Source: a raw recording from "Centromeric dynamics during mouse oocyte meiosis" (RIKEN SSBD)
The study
A set of confocal time-lapses of mouse oocytes in meiosis, concerning SUMO, PIAS ligases, Sgo2 and PP2A at centromeres, and centromeric cohesion.

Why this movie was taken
It is one of several recordings of oocytes expressing mNeonGreen-PIAS(dn)-Rec8f-CENP-C, a dominant-negative PIAS tethered to kinetochores through what is, by its name, a cleavable Rec8 fragment. Companion recordings use a version named non-cleavable (nc), so the set presumably compares the two. This raw file was not chosen for what it shows and may be uneventful. Left: fluorescence, maximum projection of 10 planes 2.6 µm apart; green is the mNeonGreen fusion, magenta is H2B-mCherry (chromosomes). Right: transmitted light, middle plane only. Field 30 µm, 0.119 µm per pixel; 145 frames about 5.58 min apart, 0 to 803.1 min, with no clock printed. The stage at the first frame is not recorded. Two frames are missing and black. Whole-field jumps are probably the microscope re-centring. Images are smoothed, gamma 0.8, with one fixed contrast per channel, so a weak channel can show mostly background; bleaching is uncorrected. The projection hides depth.

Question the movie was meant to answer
Where and when is the green fusion signal seen relative to the chromosomes, does it change over time, and how do the chromosomes behave in this oocyte?

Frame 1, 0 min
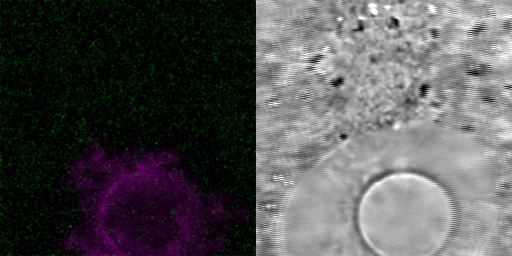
This is a fully grown mouse oocyte still arrested in prophase I. Its germinal vesicle is intact: transmitted light shows smooth nucleoplasm, clearly bounded from the granular cytoplasm, around one large nucleolus about 11 µm wide. H2B-mCherry marks chromatin as a rim around the nucleolus with clumps and strands reaching outward. This resembles the "surrounded nucleolus" arrangement typical of oocytes competent to resume meiosis, though part of the nucleus is outside the field.

After resumption, CDK1 activity normally breaks down the nuclear envelope, bivalents condense and a spindle aligns them. At anaphase I, separase cleaves Rec8 cohesin along the arms, while Sgo2-PP2A keeps centromeric Rec8 dephosphorylated and uncleaved, so sister chromatids stay paired until meiosis II.

The fusion should use CENP-C to place dominant-negative PIAS at kinetochores, where it would presumably interfere with local SUMO ligation. If the Rec8 linker is cut by separase, mNeonGreen-PIAS(dn) should leave kinetochores around anaphase I, restricting the perturbation to meiosis I; the non-cleavable version should stay.

So far, mNeonGreen shows only scattered speckle inside and outside the nucleus, with no convincing centromeric foci. The fusion may be scarcely expressed yet, or too dim to detect at this contrast.

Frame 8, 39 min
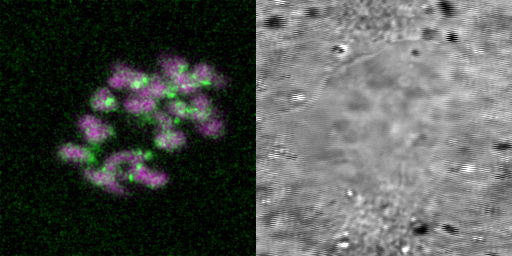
The oocyte has resumed meiosis. Its germinal vesicle is intact at 6 min, but by 11 min the nuclear boundary and large nucleolus have dissolved, as expected when CDK1 activity rises. Chromatin then draws inward and condenses. By 33-39 min, H2B-mCherry resolves into separate compact bodies, probably bivalents, loosely surrounding a chromatin-poor centre.

mNeonGreen foci are absent at 11 min, first visible at 17 min and clear by 22 min, mostly on the inner side of the chromatin mass, later at chromosome ends or edges. This fits kinetochores on telocentric mouse chromosomes. The fusion also spreads as a weaker haze over whole chromosomes, strengthening up to 39 min. Chromatin shows no such haze at 11 min, so leakage from H2B-mCherry does not explain it; excess fusion probably binds chromatin generally.

Such rapid appearance suggests that existing fusion gained access at envelope breakdown, or began binding better; in chicken cells CDK1 phosphorylation strengthens CENP-C binding to centromeric nucleosomes (PMC8942963). In a companion oocyte whose envelope breaks down only at about 78 min, foci likewise appear one frame later, so the trigger is this transition rather than time in culture. New synthesis may contribute.

The chromosomes are not yet aligned, consistent with early prometaphase I.

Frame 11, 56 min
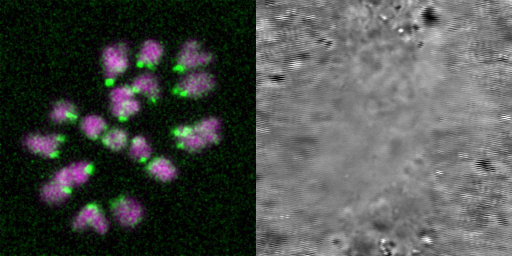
The bivalents are separating from one another and spreading outward, while their centromeres mostly stay turned toward the middle. H2B-mCherry shows the crowded group at 39 min opening by 56 min into a wider, loosely radial array of compact bodies. A few remain in an inner row, although the projection may place chromosomes from other depths there.

mNeonGreen foci look brighter and tighter, most at the inward-facing ends of the outer bivalents. The fusion still coats whole chromosomes as well, but this haze begins to thin after about 45 min while the foci sharpen, so it is becoming more restricted to centromeres. Several bivalents carry two foci on the same side, probably the kinetochores of the two homologs, so these bivalents are not visibly stretched between opposite poles.

In mouse oocytes generally, a microtubule ball grows in the centre after envelope breakdown, and chromosomes move to its surface. Probably the same is happening here, with kinetochores contacting microtubules and plus-end motors pushing arms outward, but the ball is unlabelled. The fusion therefore loads onto centromeres well before alignment and does not visibly prevent the bivalents from individualizing.

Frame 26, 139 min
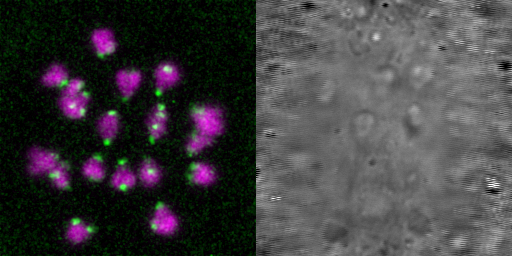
The oocyte stays in prometaphase I about two hours after envelope breakdown. Its bivalents have become rounder, smoother and better separated, but no metaphase plate has formed. At 84 min they loosely ring an open centre; the inner group then keeps rearranging, while many outer bivalents still point their centromeres inward. H2B-mCherry brightens slightly as the bodies round up, which fits continued compaction, though more H2B expression could contribute.

Some inner bivalents now carry mNeonGreen foci at opposite ends, seen from 84 min and on at least three by 139 min. Their homologous kinetochores are probably being pulled toward different poles, but these axes shift between frames, so stable biorientation is unproven. In mouse oocytes generally, the microtubule ball takes hours to become bipolar and attachments are corrected repeatedly.

The fusion becomes more strictly centromeric. The haze over chromosome bodies falls about fourfold between 56 and 139 min, while the brightest foci stay about as bright. Uniform bleaching would dim both alike, so the chromosome-wide pool is probably being lost while the centromere-bound pool is held or replenished. Persistence at centromeres is expected before separase activation.

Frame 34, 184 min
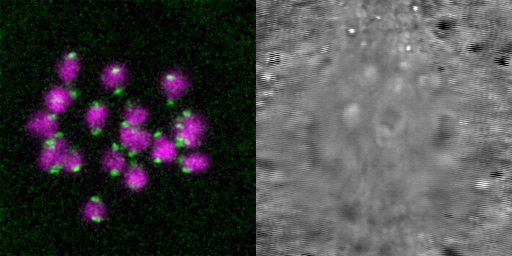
The bivalents are starting to organise around a common axis, probably because the microtubule ball is becoming a bipolar spindle, though the spindle itself is unlabelled. They remain in prometaphase I nearly three hours after envelope breakdown. The opposed mNeonGreen foci seen earlier on a few inner bivalents now mark at least five, including some near the edge of the group. Most of these pairs point in roughly the same direction, and some foci project beyond the H2B-mCherry body, as if microtubules were pulling the centromeres poleward.

The chromosomes also draw together along this axis while staying spread across it, so the open ring is becoming a loose, broad belt. Progress is uneven: inner bivalents keep shifting, and at least one still lies well outside the belt at 184 min. Attachments are therefore probably still being corrected.

The fusion persists at centromeres with no clear further loss, and no homologs separate, consistent with separase still being inactive. Tethered PIAS(dn) has not prevented these bivalents from beginning to biorient.

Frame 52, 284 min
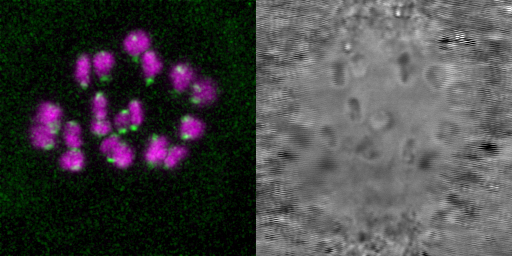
The oocyte is still in prometaphase I about four and a half hours after envelope breakdown, but more of its bivalents are now under tension along a shared axis. From about 251 min, several become distinctly longer than wide, with mNeonGreen foci at or near both ends. Microtubules are probably pulling homologous kinetochores toward opposite poles while arm cohesin and chiasmata resist. A central bivalent reaches almost 5 µm at 268 min, yet no homologs visibly part.

Alignment is slow and reversible. The broad belt I described at 184 min was not a lasting step: it reopens into a ring by 201-218 min and bivalents keep moving along the axis. The last outlier on one side joins the group by 268 min, but several still lie toward the opposite pole at 284 min, so there is no plate.

The fusion stays centromeric, consistent with inactive separase. Chromosomes lie within an organelle-poor zone in transmitted light, probably occupied by the unlabelled spindle.

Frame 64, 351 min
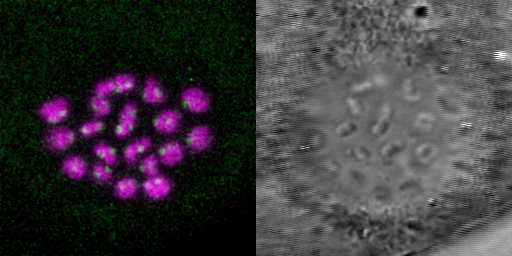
The oocyte remains in meiosis I, and its bivalents are probably gathering into a plate as the spindle tilts out of the imaging plane. Up to about 318 min, several inner bivalents lie along the shared axis with mNeonGreen foci at their ends. By 329-351 min that common direction is lost: many bodies look round with foci over the H2B-mCherry, while inner ones point in mixed directions. About 19 fill a broad disc, many in focus together in transmitted light, as expected for a tilted plate seen nearly face-on. Loss of biorientation is the alternative. "No plate" at 284 min may therefore partly reflect viewing angle.

The remaining outlier joins the disc's edge only by 351 min, though tilt could contribute.

What is probably the oocyte surface comes a few micrometres nearer the chromosomes, perhaps early actin-driven spindle migration, although tilt or focus could mimic this. The fusion remains centromeric but looks fainter by 351 min; end-on overlap or bleaching could explain that. No homologs separate, so this is not evidence of cleavage.

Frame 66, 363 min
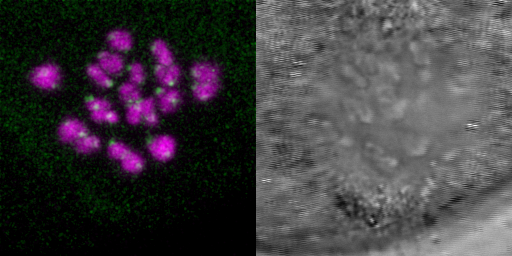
The oocyte is still in meiosis I, and its spindle has probably tilted again, bringing the bivalent axes partly back into view. Most of the change comes between 357 and 363 min: several bivalents again show mNeonGreen foci at opposite ends, pointing in roughly one direction, and some foci protrude beyond the H2B-mCherry as though centromeres were being pulled poleward. Chromosomes also go largely out of focus in transmitted light, so much of the group has changed depth.

This supports a viewing effect over lasting loss of biorientation at 351 min. Tilt is not the whole explanation, however. The group stays about as broad while neighbours crowd together and one bivalent is left well apart, so individual chromosomes are probably moving too, and there is no tight plate.

The long, two-lobed bodies at the edge are mostly neighbouring bivalents, separate at 357 min, now touching or overlapping in projection, not homologs parting. The fusion is clearly still centromeric, but its foci are no brighter than at 351 min even though they are better displayed. End-on overlap therefore does not account for all the fading, and bleaching, gradual loss or greater depth remain possible while the homologs are still joined.

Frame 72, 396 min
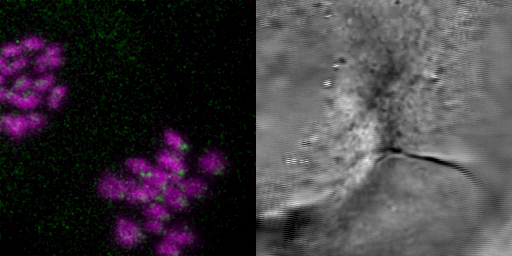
The oocyte completes anaphase I and begins extruding its first polar body, about six hours after envelope breakdown. By 379 min the bivalents have crowded into an oblique band, the closest approach to a plate, though some remain at its edges. At 385 min H2B-mCherry shows smaller, dimmer, more numerous bodies, so homologs are probably parting as separase cuts arm cohesin and resolves chiasmata. By 390 min there are two sets, about 20 µm apart at 396 min. Such an abrupt jump probably combines spindle elongation with rotation into view.

A curved membrane encloses the set nearer the surface, with a cleft beside it, as expected for cytokinesis. No laggards lie between the sets, but cropping and overlap prevent counting.

mNeonGreen foci persist at 385 min and at 396 min, more clearly in the polar-body set. They had already lost about a third of their brightness between 363 and 379 min, before any homologs parted, partly because H2B-mCherry dimmed too as the group changed depth; no further sharp drop marks anaphase. The fading is therefore not evidence of cleavage. Persistence does not exclude later cleavage either: in mouse oocytes Sgo2 delays cleavage of core-centromere Rec8 until after telophase I (PMC8629431).

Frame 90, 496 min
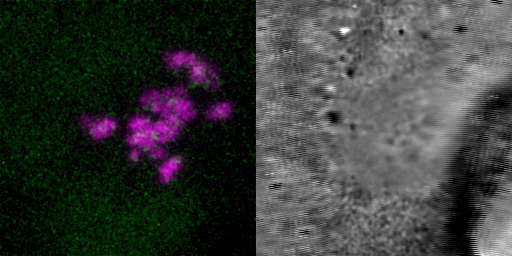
After anaphase I the oocyte goes straight into meiosis II without visibly rebuilding a nucleus. The set followed here is probably the oocyte's own, since it lies in granular cytoplasm with the cell surface nearby. It packs into a crescent by 413 min and a dense, bright mass at 429-446 min, as in telophase I. By 463 min it lengthens into a band, and by 480 min separate bodies emerge. At 496 min these have scattered, several well apart, within an organelle-poor zone probably occupied by the unlabelled meiosis II spindle.

This fits prometaphase II as CDK1 activity recovers, although tilt may exaggerate the spread. Weakened centromeric cohesion could also scatter chromosomes, but dyads cannot be told from single chromatids here.

mNeonGreen foci are distinct at 446-463 min, on a haze over the packed chromatin, and both fade between 463 and 480 min as the mass opens. Late separase cutting of the linker could do this, but oocytes carrying the non-cleavable fusion fade at the same step, so uncrowding of overlapping centromeres or loss of general chromatin binding explains it at least as well. The fusion outlasts anaphase I on some centromeres. Diffuse signal is higher in granular cytoplasm, where autofluorescence or free fusion could contribute.

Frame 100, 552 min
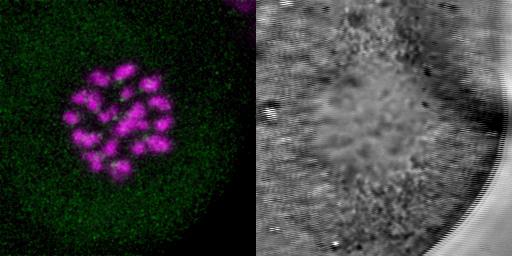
The oocyte has resolved its meiosis II chromosomes and gathered them into a compact rosette, still without an edge-on plate. By 508-513 min H2B-mCherry shows separate bodies; over the next 40 minutes outliers draw in, forming an outer ring around an inner cluster about 13 µm wide at 552 min. Unlabelled spindle microtubules probably drive this, within the organelle-poor zone, although a plate seen face-on would look similar.

Roughly 20-22 bodies are distinguishable, close to the 20 dyads expected and well short of 40 single chromatids. Wholesale loss of sister cohesion is therefore unlikely, and the scatter at 496 min was probably transient prometaphase movement; overlap could still hide a few separated pairs.

Weak mNeonGreen foci persist, several on inward-facing ends at 513-541 min, but fewer stand out by 552 min. Some fusion thus remains centromeric in meiosis II; focus, bleaching or loss could explain the fading. Meanwhile diffuse mNeonGreen in the cytoplasm around the chromosomes becomes about half as bright again, perhaps newly made fusion that is not loading. Chromatin glimpsed at the field's edge from 502 min and clearer by 541-552 min probably belongs to the polar body.

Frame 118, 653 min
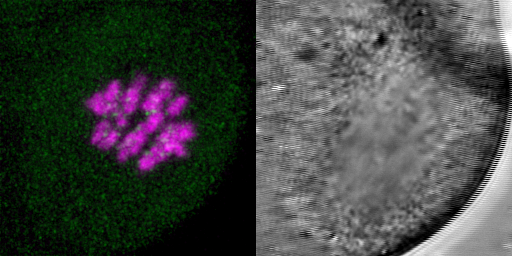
The oocyte is still in meiosis II, and its chromosomes are drawing together and taking on a common orientation, probably as the unlabelled spindle becomes bipolar. The rosette persists at 569 min. An outlier stands apart at 586 min, and by 602-619 min neighbouring bodies touch in an irregular mass. By 653 min H2B-mCherry shows many elongated bodies lying roughly parallel. The organelle-poor zone has lengthened in about the same direction, nearly along the adjacent cell surface, which would suit the surface-parallel spindle usual in mouse eggs. Some rods may be end-to-end neighbours, and tilt could contribute. There is still no narrow plate.

mNeonGreen foci are clear again at 569 and 602-619 min, so the fading at 552 min was not lasting loss. Several lie within or between bodies, as expected for dyads joined at telocentric centromeres with arms splayed outward. Crowding prevents a count, but no two chromatid sets part. The fusion therefore outlasts meiosis I on at least some centromeres, without visible wholesale separation of sisters. Diffuse cytoplasmic mNeonGreen keeps rising while the foci do not brighten. Continued synthesis is the likelier source than release at anaphase, because a companion oocyte that never divides shows a similar rise.

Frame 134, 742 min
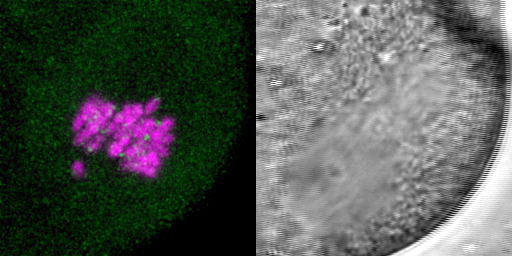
The oocyte now forms its closest approach to a metaphase II plate, probably as the unlabelled spindle lengthens and its kinetochores biorient, but alignment is not stable. The shared orientation at 653 min was not lasting: the chromosomes return to an open rosette by 669-680 min, then coalesce from 697 min into an oblique band at 714 min. In transmitted light, an organelle-poor lobe lies on each side of this band, as expected for two half-spindles, with their axis roughly along the nearby surface. By 742 min the group is broader and gapped, through tilt or renewed movement.

One small body stands apart on one side at 686 min, toward the same pole at 708-714 min, 7-8 µm from the middle of the group, cannot be identified as separate at 719-736 min, and is isolated there again at 742 min. If it is the same body each time, it makes repeated excursions toward one pole. It could be an unaligned small dyad or a prematurely separated chromatid; its projected size does not decide, and no clear mNeonGreen focus settles this. The other chromosomes do not part into two sets, and foci persist among them at 742 min, so the fusion remains on some centromeres.

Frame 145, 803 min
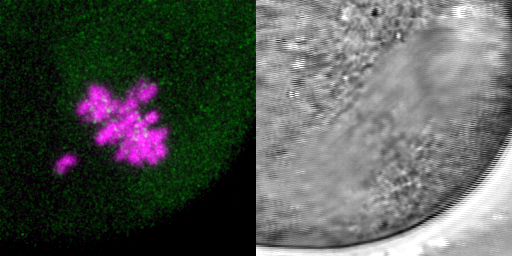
The oocyte ends the recording arrested in, or still approaching, metaphase II: its unlabelled spindle holds most chromosomes at the equator, but one or two escape toward the poles. By 753 min H2B-mCherry forms an oblique plate between two organelle-poor lobes, probably the half-spindles. This plate loosens and tightens but never divides into two sets, so there is no anaphase II.

A small body toward one pole is separate at 753 min, not at 758-764 min, near the plate at 770 min and far out again at 775 min. Another juts from the plate's opposite face at 758 and 770 min. At 781 min both stand clear, about 8 and 9 µm out on opposite sides and similar in size; both are still out at 786 min. At 792 and 803 min only one is isolated, about 8 µm from the plate's middle at the end. Such back-and-forth movement suits single chromatids, which cannot biorient stably, and the matched pair could be prematurely separated sisters. Mono-oriented dyads remain possible: one body shows a single weak mNeonGreen focus at 781-786 min, too little to count kinetochores.

Weak foci persist within the plate at 803 min, so the supposedly cleavable fusion was not fully lost after meiosis I. Whether PIAS(dn) weakened local cohesion needs controls and more oocytes.

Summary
This mouse oocyte completes meiosis I and enters meiosis II. It begins in prophase I with an intact germinal vesicle, which breaks down by 11 min, probably as CDK1 activity rises. Chromatin condenses into bivalents that spread apart by 56 min. From 84 to 284 min, unlabelled microtubules probably pull homologous centromeres toward opposite poles while arm cohesion resists: centromere foci come to lie at opposite ends and some bivalents lengthen. Alignment repeatedly loosens, partly through spindle tilt, and the closest approach to a plate comes at 379 min. Homologs probably begin parting by 385 min; two sets are evident at 390 min, and a polar body is forming at 396 min. The probable oocyte set compacts, then reopens by 480-496 min without visibly rebuilding a nucleus. About 20-22 bodies at 552 min suggest that most sister chromatids remain paired. The chromosomes form a loose metaphase II-like plate by 753 min, and no anaphase II follows by 803 min.

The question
The movie answers this partly. mNeonGreen is undetected on chromatin at 0 and 11 min, then marks centromeres from 17 min. At first it also coats whole chromosomes; this haze peaks around 39-45 min and falls about fourfold from 56 to 139 min, while the foci stay bright. Foci then fade slowly and have lost more than half their peak brightness by 379 min, before homologs part. They remain at 385-396 min, at 446-463 min over a renewed chromatin haze, and weakly within the plate at 803 min. Diffuse cytoplasmic signal rises roughly threefold in meiosis II. Retention after meiosis I is clear on some centromeres, but the movie does not show cleavage. Three companion oocytes with the non-cleavable fusion fade to a similar fraction of their own peak, and a cleavable one that never divides fades too, so bleaching, depth and turnover probably dominate. Homologs separate and a polar body forms; most meiosis II chromosomes stay grouped, but small bodies stray from 686 min. Stray bodies also appear in non-cleavable companions, one of which scatters many, but too few oocytes and no untethered control were available to judge whether PIAS(dn) affects cohesion.

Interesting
First, the fusion becomes visible at centromeres within about 11 min of envelope breakdown, and in a companion oocyte that breaks down at about 78 min it does so one frame later. Existing protein may gain access or bind CENP-C sites better; CDK1 strengthens CENP-C binding in chicken cells (PMC8942963). Appearance is certain, cause is not. Blocking translation, or inhibiting CDK1 just after breakdown, while following foci and haze would separate these possibilities.

Second, the oocyte enters anaphase I without a lasting tight plate: bivalents are still dispersed at 363 min and only band-like at 379 min. Mouse oocytes generally tolerate some misalignment, so the checkpoint may have been satisfied by attachment without full alignment. Confidence is moderate because tilt confuses alignment. Labelled tubulin and Mad2, viewed in full 3D, would test this.

Third, small bodies move in and out of the meiosis II plate from 686 min, with a size-matched opposed pair at 781 min and one body isolated at 803 min. Separated sister chromatids are plausible but unproven; mono-oriented dyads remain possible. Chromosome spreads with centromere counts, compared with non-cleavable and control oocytes, would decide.

